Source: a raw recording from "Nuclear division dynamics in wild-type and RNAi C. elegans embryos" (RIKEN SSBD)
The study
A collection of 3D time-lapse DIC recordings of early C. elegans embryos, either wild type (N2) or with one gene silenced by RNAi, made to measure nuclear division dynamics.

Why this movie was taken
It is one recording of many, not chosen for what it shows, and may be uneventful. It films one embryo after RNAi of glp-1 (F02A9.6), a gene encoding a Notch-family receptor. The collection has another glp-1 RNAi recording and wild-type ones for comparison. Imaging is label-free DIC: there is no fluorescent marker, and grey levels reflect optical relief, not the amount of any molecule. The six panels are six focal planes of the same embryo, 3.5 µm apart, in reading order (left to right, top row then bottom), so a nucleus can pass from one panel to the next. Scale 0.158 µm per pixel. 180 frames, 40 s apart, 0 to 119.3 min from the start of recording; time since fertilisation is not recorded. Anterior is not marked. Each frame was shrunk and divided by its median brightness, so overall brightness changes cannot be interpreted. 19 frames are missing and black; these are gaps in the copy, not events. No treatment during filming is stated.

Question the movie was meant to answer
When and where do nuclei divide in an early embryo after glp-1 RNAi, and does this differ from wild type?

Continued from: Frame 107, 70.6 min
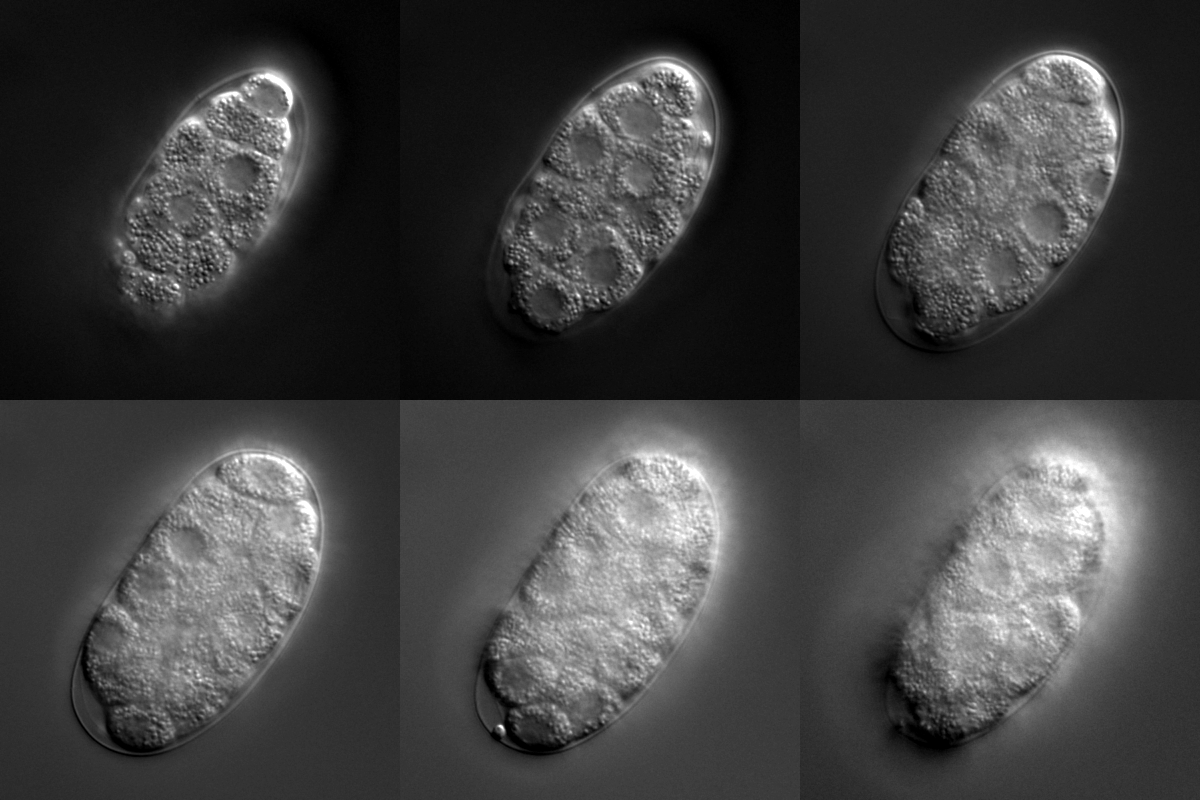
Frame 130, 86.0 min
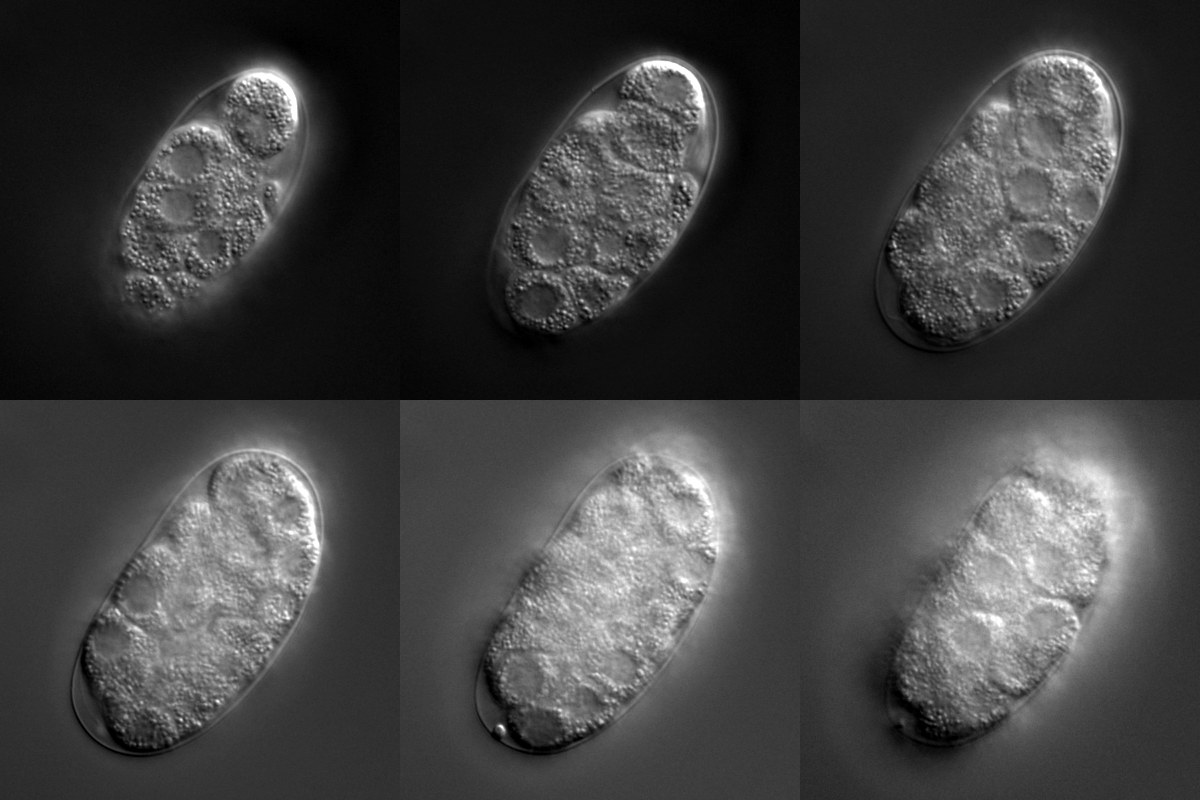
The embryo is probably gastrulating, with the two E daughters leaving the ventral surface while the AB cells pass through a longer interphase. Ea's large nucleus in the posterior ventral half lay in the first two planes at 70.6 min, left the shallowest by about 80 min and appears sharply in the third at 86.0. Ep's, toward the posterior, follows a similar course, and cells now cover both sites. In wild type gastrulation begins at the 26-cell stage, when apical myosin constriction drives Ea and Ep inward (PMC10081768) and neighbours close over them; neighbours spreading alone could also contribute here.

The slower lineages divide meanwhile. MSa and MSp lost their nuclei by about 75 min and clefts cut them by 76, some 20 min after MS divided, so more nuclei line that flank by 86.0. On the posterior dorsal side a large nucleus, probably a C daughter's, was lost by about 84 min as its cell rounded. The rounded cell that bulges ventrally at the posterior tip keeps its nucleus and is probably P4, since it continues from the small lobe set off at 67.3 min.

No general AB furrowing wave is evident 19 min after the last, fitting continued cycle lengthening. E internalisation does not require GLP-1, so no knockdown effect is evident.

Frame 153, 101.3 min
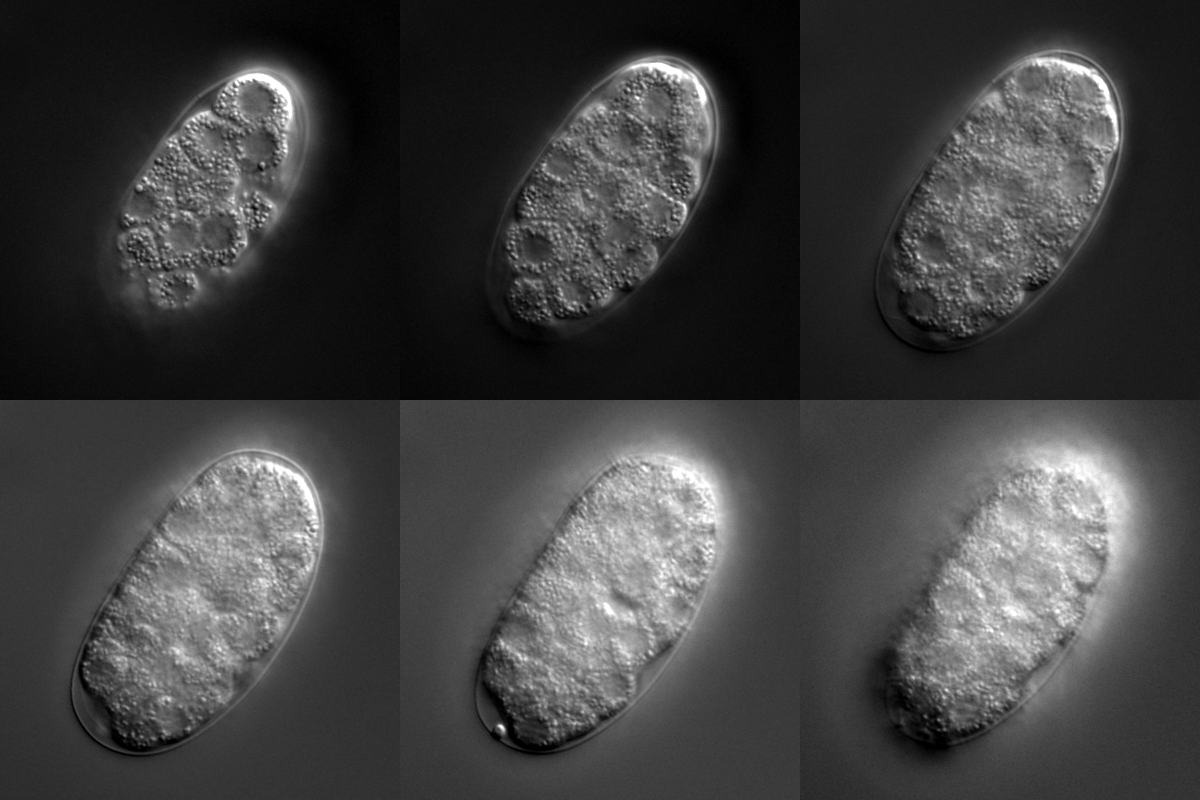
The AB lineage has probably completed another division round, taking the embryo to roughly 40–50 cells, though these planes do not permit an exact count. Large AB nuclei remained crisp dorsally at 88.6 min but were lost by 91.3. Clefts notched the anterior surface from about 92 min, then the cells flattened together, and smaller nuclei have re-formed in the ventral planes. Furrows come about 25 min after the previous AB wave, against 18–19 before, so the cycle continues to lengthen, as in wild type.

At the posterior ventral tip two cells rearrange rather than one dividing. The nucleus of the rounded cell, probably P4, grows faint at 88–91 min and shows again by 93 near that cell's anterior edge. The second nucleus now beside it, probably D's, was already distinct in the next plane at 86–90 min and slid into the shallowest plane.

Ep's large nucleus stays in the third plane until about 99 min and has faded by 100.7, so the internalised gut precursors may now be dividing, although defocus could look similar. Two flank nuclei in the third plane outlasted the AB wave and faded between 96.0 and 101.3 min, suggesting later mitosis in the MS lineage or movement out of focus. The AB wave stays broadly synchronous, but DIC cannot reveal the fate changes expected after glp-1 loss.

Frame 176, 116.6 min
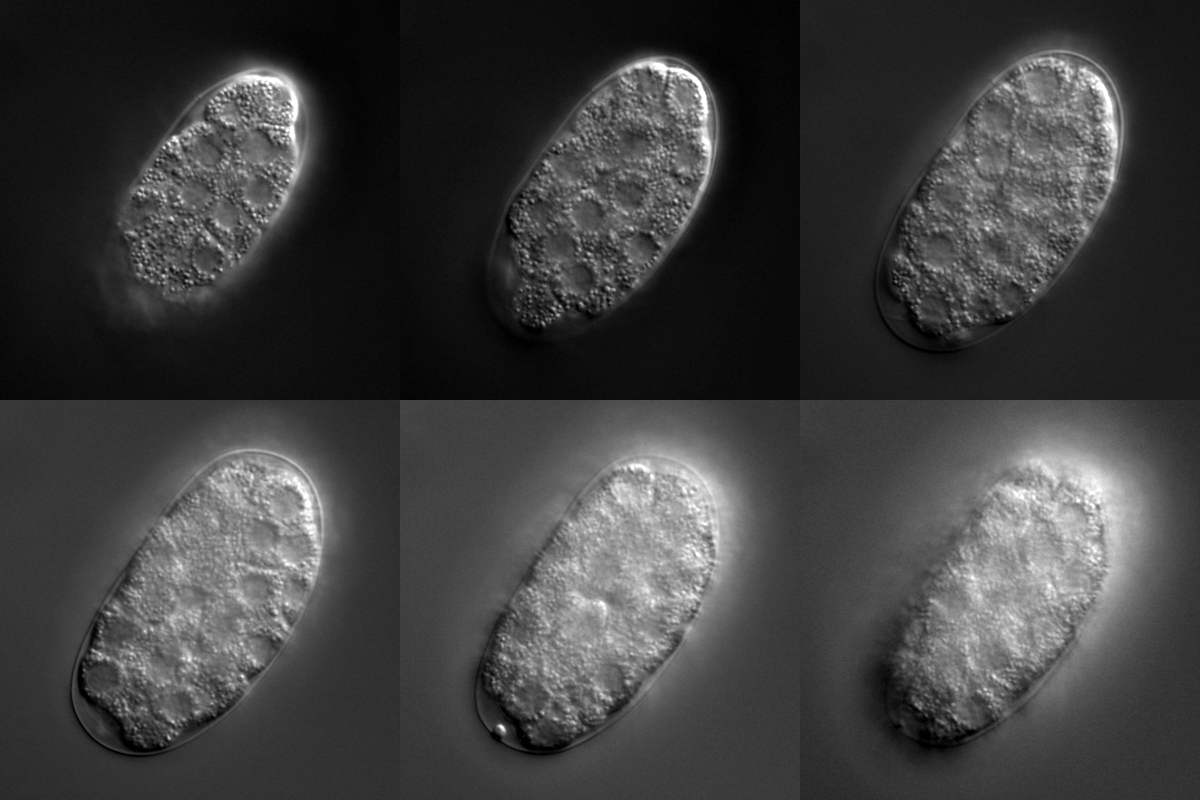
Most cells are in a long interphase while a few slower lineages divide and the ventral surface tightens, so gastrulation is probably continuing. Small nuclei have enlarged into crisp, smooth discs across the three ventral planes, and several more are now sharp along one flank in the fourth plane. Almost 25 min after the last AB furrows, no new embryo-wide wave is visible. That fits a cycle at least about as long as the previous 25 min.

The clearest local division is at the posterior ventral tip. The cell there, probably D, carried its nucleus from the shallowest into the second plane by 104 min, lost its outline by about 107, and by 108.7 min a cleft separates two small rounded lobes that then flatten. A rounded posterior cell in the deepest planes at 113–114 min has also flattened by 116.6, perhaps after dividing, though shifting between planes could look similar.

The gaps between ventral cells have largely closed. Apical constriction or spreading neighbours could explain this, and most lineages are now uncertain. Timing still looks ordinary; failed pharyngeal induction after glp-1 loss would not yet be recognisable.

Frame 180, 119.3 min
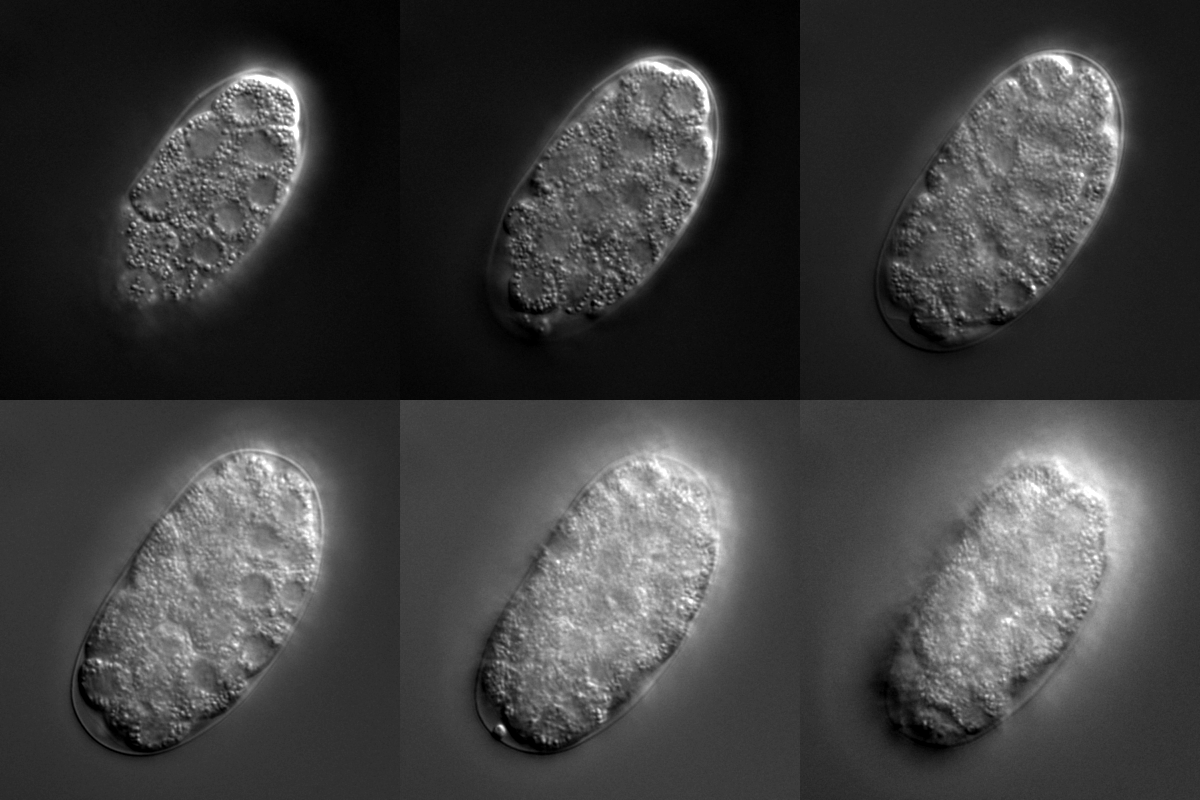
The embryo ends the recording still rearranging, with a probable local mitosis at the anterior tip and perhaps the first cells of another AB round. The anterior-tip cell, whose nucleus was crisp in the third plane at 115.3 min, no longer shows it by 117.3. A rounded cell stands out at that tip in the second plane from 117.3 min, and by 119.3 a smaller lobe lies beside it, consistent with envelope breakdown and cytokinesis, although a cell pushed ventrally could look similar. The position, beside the probable polar body, suits an AB descendant, while the posterior tip shows no such change.

Several central nuclei in the second and third planes also blur, about 27 min after the last AB furrows. Others, in the shallowest plane and along one flank, stay sharp or become clearer, so cells changing depth could explain part of this, and no embryo-wide wave is established.

Across the movie, division order and lengthening AB cycles looked ordinary. The intervals stay within a minute or two of those in wild-type recordings of this collection, with no obvious glp-1 effect. That fits a receptor needed mainly for fate, but knockdown itself cannot be verified here.

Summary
The zygote entered the movie in prophase. Its pronuclei met by 0.7 min as the pseudocleavage furrow relaxed, then centred and turned by 2.0 min, probably through dynein pulling on microtubules. An off-centre first division, furrowing from 6.7 min, gave a large AB and small P1 by 10 min. Lineage-specific clocks then set division order: AB furrowed at about 20 min, P1 at 22, ABa and ABp at 33–35, EMS at 37 and P2 at 41. Nuclei swelled in interphase and vanished at mitosis, while rounding cells flattened again inside the confining eggshell. AB descendants furrowed in near-synchronous waves at about 49, 67 and 92 min. Between them came MS just before 56 min, E at 56–57 and probably C at about 61; P3 divided at about 67 and MSa and MSp at 76. From about 80 min the nuclei of Ea and Ep left the ventral surface, suggesting gastrulation. The ABp–P2 and AB–MS contacts formed. In wild type these carry signals to GLP-1, but DIC shows neither signalling nor fate. At 119.3 min the embryo was still rearranging, with a probable mitosis at the anterior tip.

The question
Largely answered for timing up to about 67 min, partly after that. Times and rough positions are clear for AB before P1 (20.0–22.7 min), ABa and ABp transversely (33.3–35.3), EMS along the long axis (36.7–38.7), P2 with a small ventral daughter (41.3), AB descendants (49), MS and then E lengthwise (56–57), C dorsally (about 61), and P3 with a small ventral daughter (67). The later AB waves (66–68 and 91–93 min) give approximate times only. After about 70 min crowding, 3.5 µm planes and missing frames prevent tracking every nucleus.

Three wild-type recordings of the collection, timed by the same bursts of change between frames, give successive AB intervals of about 13, 15, 15–17 and 24–25 min, against 13, 15, 18–19 and 25 here. From AB's furrow to the wave at 92 min takes 72 min here, 72 in the other glp-1 RNAi recording and 67–71 in wild type. I saw no gross difference. A delay of a minute or two in the third interval cannot be separated from temperature or embryo-to-embryo variation, and knockdown was not verified.

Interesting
AB cycles lengthened progressively: furrow intervals were about 13, 15, 18–19 and 25 min, and the wild-type recordings lengthen alike. In other wild-type embryos AB cycle time rises as cell volume falls (PMC4309120), so shrinking cells or diluted cell-cycle factors could explain this. I am confident of the trend. Histone and PCNA reporters, in wild-type and glp-1 RNAi embryos at one temperature, would show which phase lengthens.

E's nucleus moved against the P3 contact by 44.0 min, 12 min before E divided. This could reflect cortical pulling prompted by P3, or crowding. The movement is fairly certain, its cause is not. Labelled centrosomes and membranes, plus ablation of P3, would separate these.

P3's nucleus shifted from the ventral planes at 44.0 min toward the fourth plane by 56.0, as E enlarged and divided. When P3 divided at 67 min its small daughter, probably P4, returned to the ventral surface. Neighbours could be displacing the germline cell passively, or it could be moving with adhesive contacts. I am moderately sure of its identity. A P-granule marker with membrane imaging, and E division delayed by laser, would test it.

